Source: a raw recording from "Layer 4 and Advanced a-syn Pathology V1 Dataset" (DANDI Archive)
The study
Alpha-synuclein preformed fibrils, which seed Lewy-like aggregates, were injected into mouse primary visual cortex (V1), and neuronal calcium was imaged there in vivo months later. The collection covers layer 4 (Scnn1a-Cre:GCaMP8s mice, 3-6 months) and an advanced stage (Thy1-jRGECO1a mice, 11-13 months).

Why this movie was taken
It is one of many runs, not chosen for its content. Live Thy1-jRGECO1a mouse 1235, V1, 13 months after injection; the file does not say whether it received fibrils or was a control. The run is labelled DG, read as drifting gratings; stimulus times are not stored. Two-photon imaging of jRGECO1a, a red calcium indicator in excitatory neurons that brightens when they fire; it does not label aggregates. Left: fluorescence, fixed contrast. Right: rise above baseline (dF/F against each pixel's 30th percentile in this clip), black 0% to white +18%; fine speckle is noise and embossed edges are tissue motion. Excerpt of raw frames 783-1382 of 1500, taken at 10 Hz, 4 averaged per movie frame (0.4 s apart), 0 to 59.6 s; rigidly aligned and smoothed in time and space, so brief events are blurred. No bleaching correction. Scale not recorded; the picture may be rotated or mirrored.

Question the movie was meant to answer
Does calcium fluorescence in this V1 field change during the visual stimulation run, and if so where, when and for how long?

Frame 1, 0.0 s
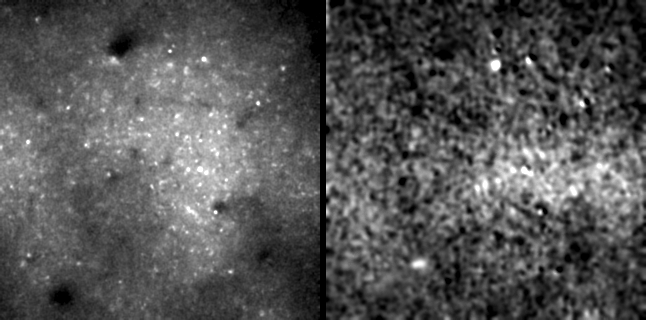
Excitatory neurons of mouse V1 are seen here through jRGECO1a, which binds the calcium that enters when they fire and brightens. The diffuse glow is mostly neuropil, the tangle of dendrites and axons between cell bodies, and no somata stand out clearly. The dark, signal-free patches are probably blood vessels crossing the plane or shading it from above. The sharp puncta could be dendrites or axons cut in cross-section, but jRGECO1a is known to accumulate in lysosomes, and lipofuscin builds up in ageing neurons, so a bright spot need not be an active one. None of them can be read as alpha-synuclein aggregates.

In healthy V1, drifting gratings drive neurons tuned to their orientation and direction, and neuropil reports the pooled activity. The run tests whether such responses occur in this old cortex, whose treatment is unknown.

At the start, activity is weak and uneven. The neuropil beside the small central vessel sits modestly above baseline in a broad band, and a few compact spots rise further, including two isolated ones that may be single active processes or cells. Paired bright and dark edges at the vessel and some puncta are tissue motion, which could contribute to the band too. Without stimulus times or earlier frames, I cannot say whether this is evoked, spontaneous or a decaying response.

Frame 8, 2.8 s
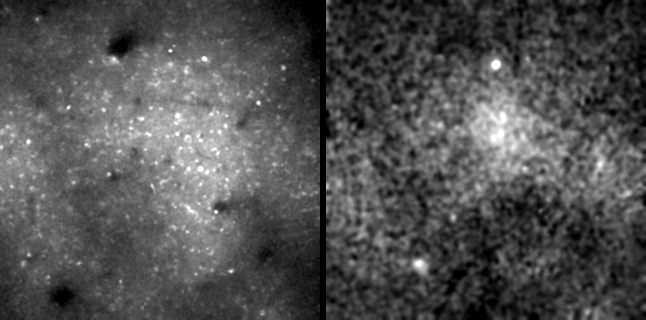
Local neuropil activity has probably changed place. The band beside the small central vessel fades by 0.8 s and partly recovers by 1.6-2.0 s. Between 2.0 and 2.4 s a diffuse patch then brightens between that vessel and the large dark one, and at 2.8 s it is still up, with a few compact hot spots inside. A rise this quick fits calcium entering many neighbouring dendrites and axons as a local group fires together, perhaps neurons sharing a tuning or input.

The tissue around and beyond the small vessel darkens over the same steps. Less firing could explain that, but so could a slight change of focal depth, which rigid alignment cannot correct. The patch lacks the paired edges of sideways motion, so depth shift is the main rival. Whether a grating drove it remains unknown.

The two isolated spots stay bright throughout. jRGECO1a typically decays within about a second after brief firing, so they reflect sustained activity or a slow, non-spiking change.

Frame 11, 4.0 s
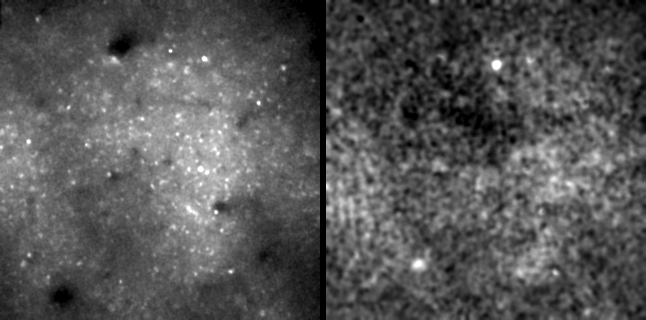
The local rise between the two vessels was short-lived. The patch weakens by 3.2 s, is gone by 3.6 s, and at 4.0 s part of that tissue sits below its surroundings. It was therefore up for about 1 s, and its fall of roughly a tenth of the fluorescence within 1.2 s fits jRGECO1a releasing calcium after a brief joint burst of firing.

As it falls, the neuropil around and beyond the small central vessel recovers, most clearly beside the vessel. Activity could have passed between neighbouring groups, but a tilt or shift in depth would also make such a see-saw. Several puncta inside the patch dim in the fluorescence view, as active processes going quiet would. The fall begins at 3.2 s while fine detail is still as crisp as at the peak, which favours firing; by 4.0 s the whole field has softened slightly, so movement may deepen the low. I would still say local firing is the likelier cause, without excluding a depth change.

A faint curved outline beside the small vessel at 3.6-4.0 s might be a soma rim, but it is too weak to call.

The two isolated spots hold through the whole reversal, so whatever sustains them is not tied to the surrounding neuropil.

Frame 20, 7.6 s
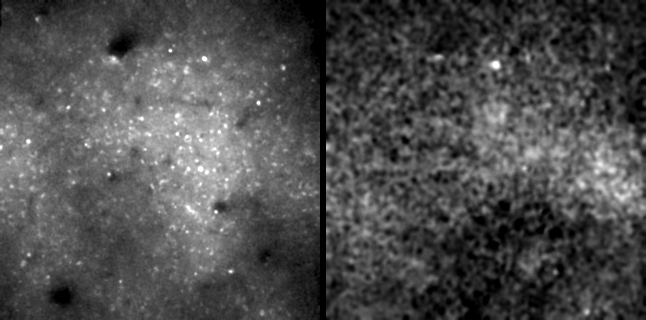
The brain moved within its frame, and the neuropil then shifted pattern again. At 4.8 s the puncta smear into short streaks, settling by 5.6 s; the animal probably moved. Locomotion often raises V1 firing, but no field-wide rise follows.

The tissue between the two vessels stays low and dips further by about 6 s. By 7.2-7.6 s it recovers, and neuropil beyond the small vessel, toward the field edge, rises while tissue around that vessel falls below baseline. A local group may be firing there, but the see-saw resembles the one near 2.8 s. Fine detail between the vessels was already crisp again by 6.4 s, at the bottom of the dip, so a return of focus does not explain the recovery well.

One isolated spot, the one farther from the small vessel, starts to fade with the movement: its excess over the neighbouring tissue falls from about 18% at 3.6 s to 11% at 4.8-5.6 s and about 6% by 7.2 s. It does not return once the tissue steadies, and the small punctum beside it stays bright, so its sustained calcium probably ended rather than the spot leaving focus. Its partner persists, weaker by 7.6 s, so the two are not locked together.

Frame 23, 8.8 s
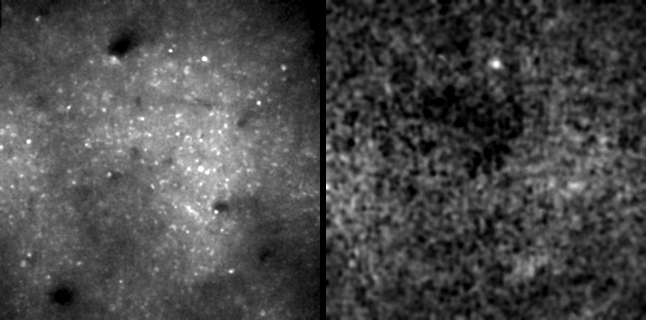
The neuropil rise lasted about a second and has largely ended. It still spanned the tissue between the two vessels and out toward the field edge at 8.0 s, faded by 8.4 s, and by 8.8 s the tissue between the vessels was below baseline. The edge-side part faded later, leaving a weak band and one small bright patch, perhaps a few processes whose calcium had not yet cleared.

Tissue around the small central vessel meanwhile returned to near baseline. This repeats the reversal of 2.8-4.0 s, about 5 s later. Grating-driven firing in two neighbouring groups could produce such a repeat, but two cycles without stimulus times cannot show it. The small ring and several puncta between the vessels dim again as the neuropil falls, and the thin dark line nearby, perhaps a capillary, stands out less against its surroundings. Fine detail stays crisp. Processes losing calcium around an unchanged capillary would do all three, so firing is somewhat better supported here than a depth shift, which remains possible.

The remaining isolated spot stays bright, again independent of the surrounding neuropil.

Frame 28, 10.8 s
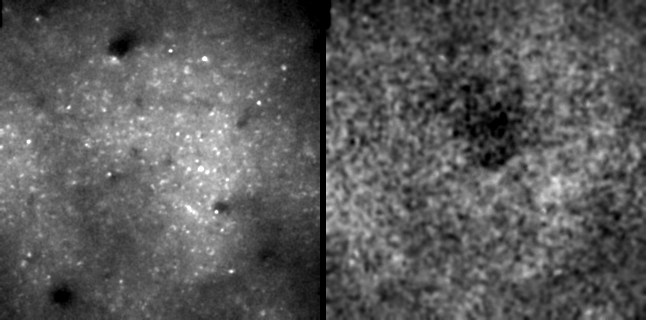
The neuropil beside the small central vessel regains signal and, by 10.8 s, a weaker rise spreads across much of the field. Between the two vessels, a compact patch does the opposite: it is lowest at 9.2 s, recovers a little by 10.0 s, and is still below its surroundings at 10.8 s. This could be one local group going quiet while its neighbours fire, but a shift in depth or shading by a dilating vessel above would also darken it.

The last isolated spot loses its calcium over about two seconds. Its excess over the surrounding tissue slides from about 28% at 8.4 s to 18% at 9.6 s and 13% at 10.8 s, leaving only a faint spot. jRGECO1a itself halves within about 0.4 s or less once firing stops in V1 (PMC4846379, PMC6181368), so the calcium is being cleared slowly or the firing wanes in steps. The spot is about one and a half times as wide as the sharp puncta, so a thick dendrite or small soma fits better than a bouton.

Paired edges at the puncta show the tissue moving from 9.2 to 10.4 s, and the partner spot also faded during movement, so a change in arousal could explain both endings. Loss of focus is less likely, because the puncta beside the spot keep their brightness and the spot stays faint once the field is crisp again. The broad rise follows this movement, so arousal-related firing is possible but unproven. The small patch near the field edge lasts until 9.6 s, then fades.

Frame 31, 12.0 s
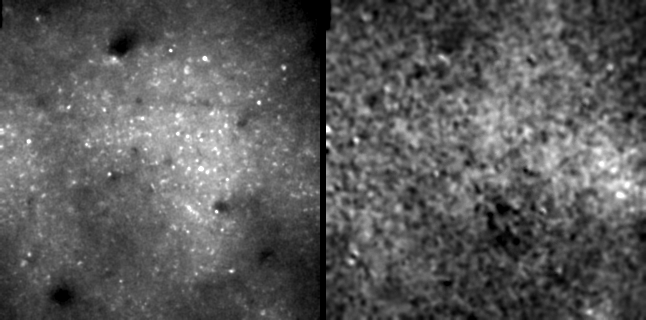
The neuropil rise narrows and moves across the field. At 11.2 s it is strongest beside the small central vessel, by 11.6 s it reaches the nearby field edge, and at 12.0 s it peaks there, with several compact spots that were weak or absent at 10.8 s. Calcium entering a cluster of dendrites or boutons as a local group fires would fit, especially as these spots lack strong dark partners.

The low patch between the two vessels recovers by 11.6 s, while tissue on the other side of the small vessel drops below baseline by 12.0 s. This is the third such see-saw, about 4 s after the last. Repeated gratings could pace it, but so could rocking depth: paired edges at puncta along the opposite field edge show the tissue still shifting, and new spots could be entering focus.

A thin curved line flanks the small vessel, clearest at 11.2 s. If it is the outline I noted at 3.6-4.0 s, a long process or capillary wall now seems likelier than a soma rim.

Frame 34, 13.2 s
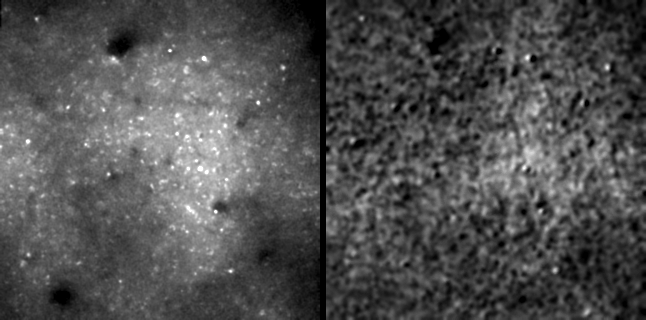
The local rise near the field edge ends, and neuropil across the field settles back toward baseline. The cluster of compact spots holds through 12.4 s, is mostly lost by 12.8 s with one faint remnant, and is gone by 13.2 s. Being up for about 1 s, then fading within roughly half a second, fits calcium clearing from a local group of dendrites or boutons after brief firing.

Neuropil between the two vessels strengthens slightly at 12.4 s, as the edge cluster still shines, then weakens into a modest patch nearer the small vessel. The overlap suggests neighbouring regions can be up together rather than simply trading places. The depressed tissue beside that vessel largely recovers by 13.2 s.

Paired edges sharpen at many puncta from 12.8 s, so the tissue moves as the cluster fades. Sideways motion should displace those spots rather than erase them, but an accompanying depth shift could remove them. Firing therefore remains plausible but unproven, and its link to a grating unknown.

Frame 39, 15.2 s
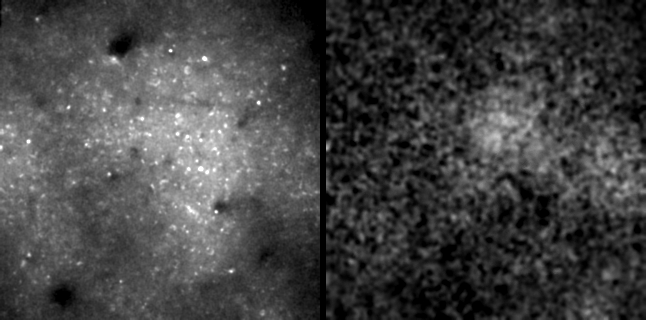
Neuropil activity returns to the tissue between the two vessels, and the field-edge tissue rises with it. At 13.6 s that between-vessel tissue dips on the large vessel's side, while neuropil nearer the small vessel holds a broad rise, sharpest as a band at 14.0 s. The rise spreads between the vessels by 14.4 s and narrows to a compact patch by 15.2 s, as tissue around and beyond the small vessel falls below baseline.

This resembles the two-site pattern near 8.0 s, so the same two groups may be firing together, perhaps through shared tuning or input. A return to the same focal depth would also repeat it. Paired edges largely vanish by 14.8 s while the patch persists, which argues against sideways motion but not a depth offset.

The darkening hugs the small vessel and includes a curved dark line; local dilation absorbing light might contribute. With rises now spaced roughly 3 to 5 s apart, grating pacing remains unproven.

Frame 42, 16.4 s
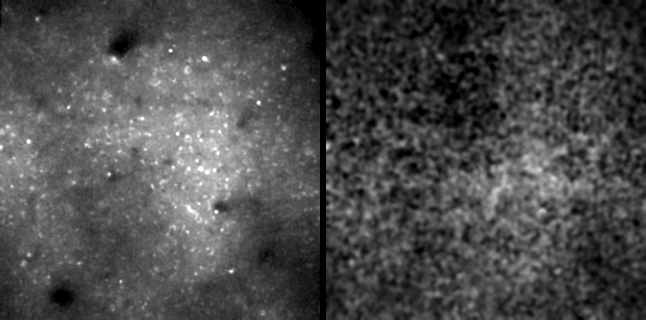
The neuropil between the two vessels reaches its peak and then goes quiet, as activity slides toward the small vessel. The patch is strongest at 15.6 s, when the field-edge tissue is also still up. By 16.0 s it stretches toward the small vessel as the edge fades. By 16.4 s its far part, nearest the large vessel, is below baseline and only a weaker rise remains beside the small vessel. Overlapping local groups firing in sequence could do this, with jRGECO1a in the first releasing calcium within half a second.

A few puncta near the large vessel dim with the dip, which a tilting focal plane could also cause, but fine detail there stays as crisp as at the peak, so defocus is not evident. The tissue around and beyond the small vessel recovers over the same steps, so lasting vessel dilation looks less likely as the cause of its earlier darkening.

A thin curved line beside that vessel brightens at 16.0-16.4 s without a strong dark partner. It could be an active dendrite, or a process entering focus.

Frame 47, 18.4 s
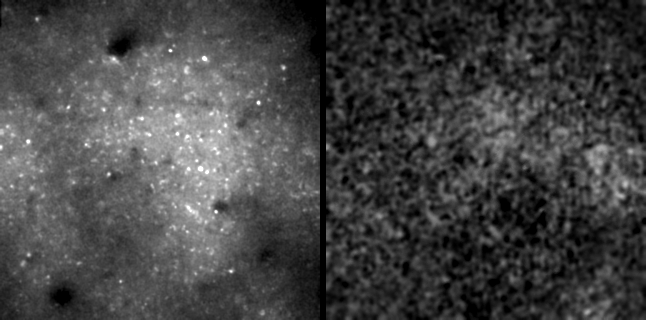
Neuropil activity reverses direction, sweeping from beside the small vessel back toward the large one. At 16.8 s a broad rise surrounds the small vessel while tissue nearer the large vessel sits at its lowest. By 17.2 s the rise narrows to the small vessel's near side, and by 17.6 s it peaks between the vessels, where that low has recovered. It then weakens as tissue around the small vessel falls below baseline by 18.0 s.

Neighbouring groups firing in turn, or a travelling cortical wave, could do this. Retracing the slide of 15.6-16.4 s would also suit a rocking focal plane, and puncta between the vessels brighten again as the neuropil returns. However, the fine detail is equally crisp at 16.8 and 17.6 s, so nothing in the tissue's structure reports a change of depth, and I would not rank it above firing. Only about 2 s separates this peak from the one at 15.6 s, so the 3-5 s spacing I noted looks irregular, weakening grating pacing.

A cluster of compact spots appears at the field edge by 18.0 s and strengthens by 18.4 s, as the between-vessel rise fades. This may be the 12.0 s cluster firing again, or returning to focus. The thin curved line is lost by 17.2 s.

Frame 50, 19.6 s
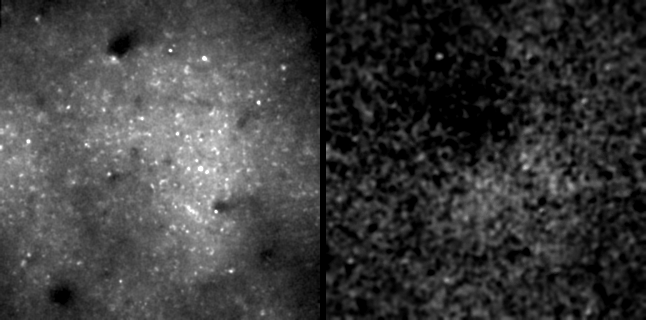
Neuropil activity slides toward the small vessel again, while the tissue nearer the large vessel falls silent. The between-vessel rise persists, broadened, at 18.8 s. By 19.2 s its large-vessel side is below baseline, and by 19.6 s that low is deep and wide while the tissue beside the small vessel has recovered into a diffuse rise. This repeats the slide of 15.6-16.4 s. Local groups firing in sequence would explain it. A tilting focal plane is less convincing here, because fine detail inside the low stays crisp and the thin dark line, perhaps a capillary, stands out slightly less rather than more, as it would if the processes around it had lost calcium. A small change of depth cannot be excluded.

The field-edge cluster fades at 18.8 s and is lost by 19.2 s, again lasting about 1 s, as a brief burst of calcium would.

A compact pair of spots brightens near the small vessel at 18.8 s, peaks around 19.2 s and weakens by 19.6 s. It could be active processes, but it overlies bright puncta, where slight movement also changes signal.

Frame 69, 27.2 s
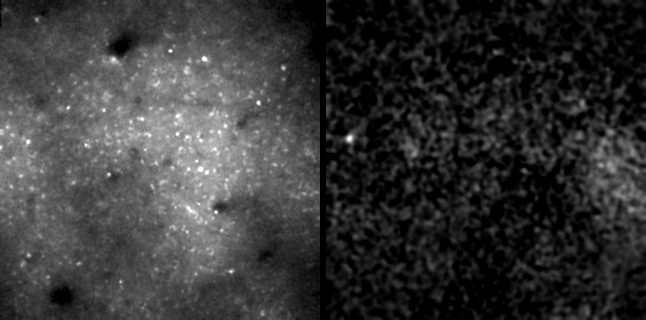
The neuropil keeps cycling, now at a fairly steady pace. Its rise lies between the vessels and toward the field edge at 20.8 s while tissue beyond the small vessel is low, and is still between the vessels at 22.0 s. By 23.2 s it is a broad patch nearer the small vessel, with the large-vessel side low. At 24.4-24.8 s only weak signal remains between the vessels and at the edge; near 26 s the broad patch returns. By 27.2 s, only the field-edge tissue is raised and tissue around the small vessel is below baseline.

The field edge peaks near 21.2, 24.4 and 27.2 s and the tissue around the small vessel near 23 and 26 s, so the two regions take turns with a period close to 3 s. Alternating local groups, or a wave crossing the field, could produce this. A repeated stimulus could pace it, but so could an intrinsic rhythm, and two or three cycles do not separate them. A rocking focal plane remains possible: a dark spot beyond the small vessel, probably another vessel, is clearer at 27.2 s than at 19.6 s.

A compact spot stands out near the opposite edge at 27.2 s. It could be a process taking up calcium, but it lies beside a bright punctum, so slight movement could also create it.

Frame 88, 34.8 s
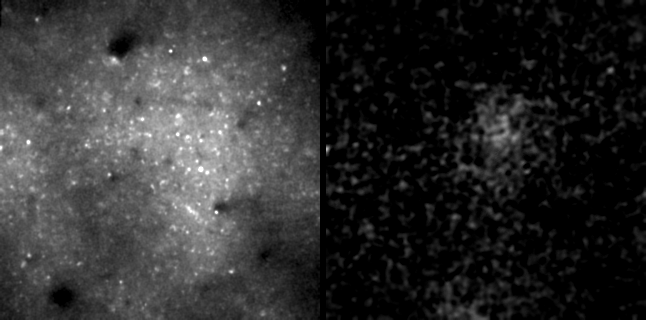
The neuropil loses signal over most of the field, while one patch between the two vessels keeps returning. At 28.4 s, as the field-edge rise fades, a broad rise fills the tissue on the small vessel's near side. It is weak by 29.6 s, when faint signal returns to the edge, peaking there near 30 s. The between-vessel patch is up at 31.2 and 32.4 s, strongest near 31.6 s, lost at 33.6 s, and back, more compact, at 34.8 s. A local group firing in bouts could do this.

At 33.6 s nearly the whole field is low, deepest around the small vessel, so tilt alone does not suffice. The puncta are as crisp at this low as at the 31.6 s peak, so a shift of the whole plane in depth is not evident. Less firing across the field, with lower arousal, is a simpler reading; blood absorbing light above could add a little, though in other mice such occlusion changes V1 fluorescence by only about 1% on average at locomotion onset (PMC12119086). Bleaching could lower the background gradually, but not explain the patch's return.

The compact spot near the opposite edge is gone by 28.4 s, too brief to separate firing from movement. A weak rise appears at another field edge at 34.8 s.

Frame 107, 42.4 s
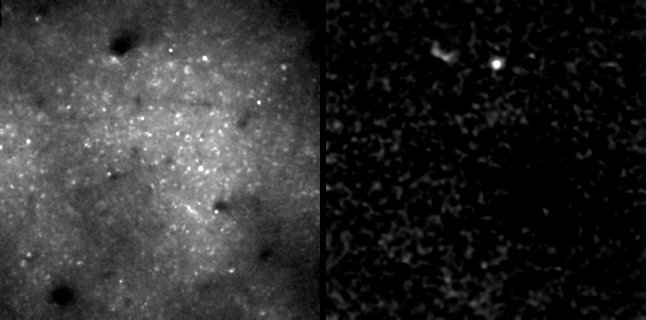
A single compact source, probably one soma or thick process, takes up calcium and holds it while the neuropil goes quiet. It lies near the large vessel, starts to brighten at 38.0-38.4 s, is halfway up by about 38.8 s, and levels off by 41 s. It sits exactly where the isolated spot faded near 10 s, so the same structure has switched on again. It has no strong dark partner, and the bright puncta beside it do not change, so firing explains it better than sideways motion or a return of focus. A climb of two to three seconds is slower than one burst would give, suggesting repeated firing that builds up calcium, or a slow release from internal stores.

The neuropil loses its patch by 36.0 s, then rises broadly at 37.2 s, strongest near the small vessel. At 38.0-38.4 s the rise centres there and reaches the nearby field edge. A patch returns between the vessels at 40.0-41.2 s, peaking near 40.4 s, and nearly vanishes by 42.4 s, with a deep low around the small vessel. The 37.2 s recovery shows that the field-wide low of 33.6 s was reversible.

A curved spot at 42.4 s follows the large vessel's margin, so a small change in vessel position or width is likelier than firing.

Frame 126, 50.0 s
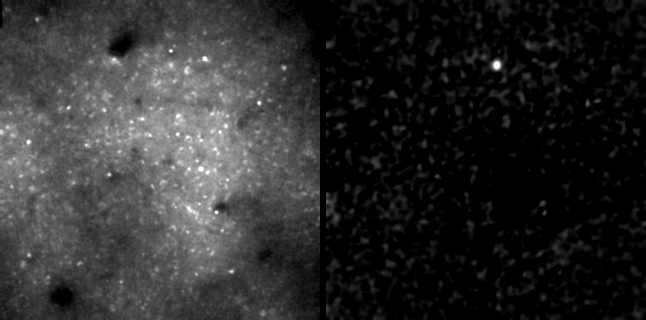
The compact source near the large vessel stays high in every frame through 50.0 s, about 11 s after it reached half its height. jRGECO1a normally loses the calcium from a brief burst within about a second, so this soma or process is probably firing repeatedly or holding raised internal calcium. Its excess over the surrounding tissue stays at about 35-39%, so it shows no real easing. It holds while the neuropil around it rises and falls and while neighbouring puncta keep their brightness, which makes a focal shift unlikely; its return to the earlier spot's site argues against a moving fluorescent body. Such persistence would outlast a typical grating, but cannot be assigned to pathology.

The neuropil is mostly quiet. A weak rise reaches the field edge at 44.8 s, another surrounds the small vessel at 46.0-46.4 s, and a third touches tissue near the large vessel by 47.6 s, between wide lows at 43.6 and 48.8-49.2 s. The rise at 46.4 s coincides with slight softening of the field, so movement contributes or accompanies it. These rises are weaker than the early ones, so bleaching may contribute. The curved signal at the large vessel's margin is gone by 44.8 s.

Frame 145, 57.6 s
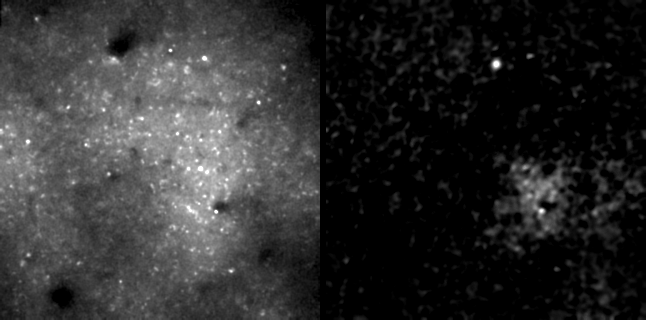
A local population of excitatory processes around the small vessel probably fires together at the end of this interval, after several quiet seconds. The neuropil is lowest at 51.2-52.4 s, recovers faintly by 53.6 s and forms a weak patch at the small vessel by 54.4-55.2 s. That patch fades, and by 56.0 s a separate streak of tissue reaching from beyond the small vessel to the field edge rises briefly instead. At 57.6 s the small-vessel patch is back, broad and much stronger, about 5% up within 1.6 s, with a weaker rise reaching the nearby field edge. So strong a return means bleaching alone cannot explain the weak rises I noted before 50 s.

The tissue between the vessels stays mostly low. Streaked edges at 56.4 s show movement just before the rise, making arousal-related firing as plausible as a grating response; the puncta stay crisp as the patch brightens, so a loss of focus is not evident, though a small depth shift could still add to it. The bright spot on the small vessel's margin is probably displacement.

The compact source near the large vessel persists through these movements, now for almost 19 s from its half-height. Sustained calcium in one soma or process fits.

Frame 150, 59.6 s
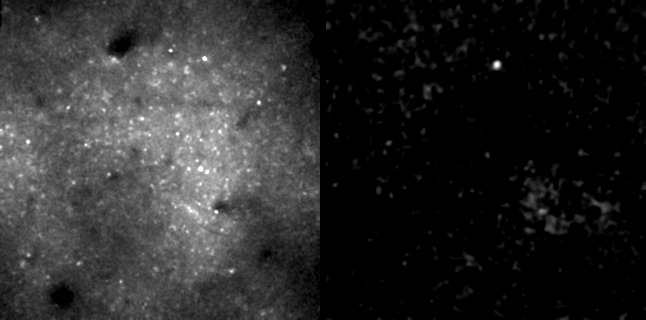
The local rise around the small vessel ends, and this time no neighbouring tissue takes over. The neuropil patch stays strong through 58.0-58.4 s, with a weaker rise out to the field edge. Its outer parts fade by 58.8 s, a core on the vessel's near side remains at 59.2 s, and only remnants are left at 59.6 s. Processes that stop firing and clear calcium over about a second would do this, with the core group active longest.

The tissue between the vessels stays low and the puncta stay crisp, so neither a simple see-saw tilt nor defocus explains this decline. The thin curved line beside the small vessel is faintly visible again by 59.6 s, as at 16.0-16.4 s; it could be an active process or a slight change of depth. The spot on the vessel's margin weakens too, consistent with displacement relaxing.

The compact source near the large vessel stays bright to the end, almost 21 s from its half-height, while the neuropil around it changes. It remains the best candidate for sustained calcium; no rise can be tied to a grating.

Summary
Excitatory neurons in this V1 field report calcium through jRGECO1a. Most signal comes from neuropil, the pooled dendrites and axons, with no clearly resolved somata. From 0 to about 32 s, neuropil rises lasting roughly 1-2 s, up to about 11%, moved between the tissue separating the large and small vessels, the tissue around the small vessel, and the field edge. Between about 15 and 32 s the last two often took turns, about 3 s apart. Later rises were sparser, with a near field-wide low at 33.6 s and a last local rise around the small vessel at 57.6-59.2 s. Fine detail stayed crisp through most rises and falls, and puncta mostly brightened with the neuropil, so local groups firing in turn is a better reading than a rocking focal plane, which is not excluded.

One compact source near the large vessel behaved differently. It stood about 28-40% above its surroundings until 8.4 s, faded over about two seconds, stayed low for nearly 30 s, then climbed from 38 to 41 s at the same site and stayed high to the end. It was probably one soma or thick process. A second isolated spot faded from 4 s and did not return.

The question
The movie answers this partly. Fluorescence does change. The compact source is the clearest case: high at 0-9 s, low at 16.4 and 34.8 s, and high from about 40 to 59.6 s. Neuropil also changes locally for about 1-2 s, as between the vessels at 2.8 s and around the small vessel at 58 s. Mean fluorescence falls about 6% over the minute, which bleaching, focal drift or lower activity could explain. Without stimulus times, no change can be called grating-evoked. Two grating runs from another mouse of the study brighten across the field in phase every 4.0 s, as a timed stimulus would produce. This field has no such shared rhythm, and its local 3 s alternation is no more consistent than rhythms seen in spontaneous runs. That argues against a strong field-wide response, but not against weak or sparse ones. Treatment is unknown, so nothing here bears on pathology.

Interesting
1. The compact source has two long high states at one location, while neighbouring puncta keep their brightness. Its changes over two to three seconds are slower than jRGECO1a, which halves within about 0.4 s in V1 (PMC4846379). This could be sustained firing or prolonged raised calcium; the same structure re-entering focus is unlikely. I am fairly confident it is calcium. Faster imaging with a calcium-independent fluorophore would test this.

2. Neuropil alternates between neighbouring regions. It could reflect local groups with different inputs or a travelling wave; neuropil patches in V1 are known to carry grating information (PMC5519560). Vessels absorbing light could add changes of about 1% (PMC12119086), less than the largest rises. I am moderately confident of a neural origin. Multi-plane imaging with running, pupil and stimulus records would settle it.

3. Many bright puncta persist from 0.0 to 59.6 s while the neuropil changes. They may be lysosomal jRGECO1a, which this mouse line is known to accumulate (PMC6181368), or lipofuscin rather than active boutons; I am moderately confident. Spectral imaging and post hoc LAMP1 staining could identify them, with phospho-synuclein staining to check for any relation to aggregates.

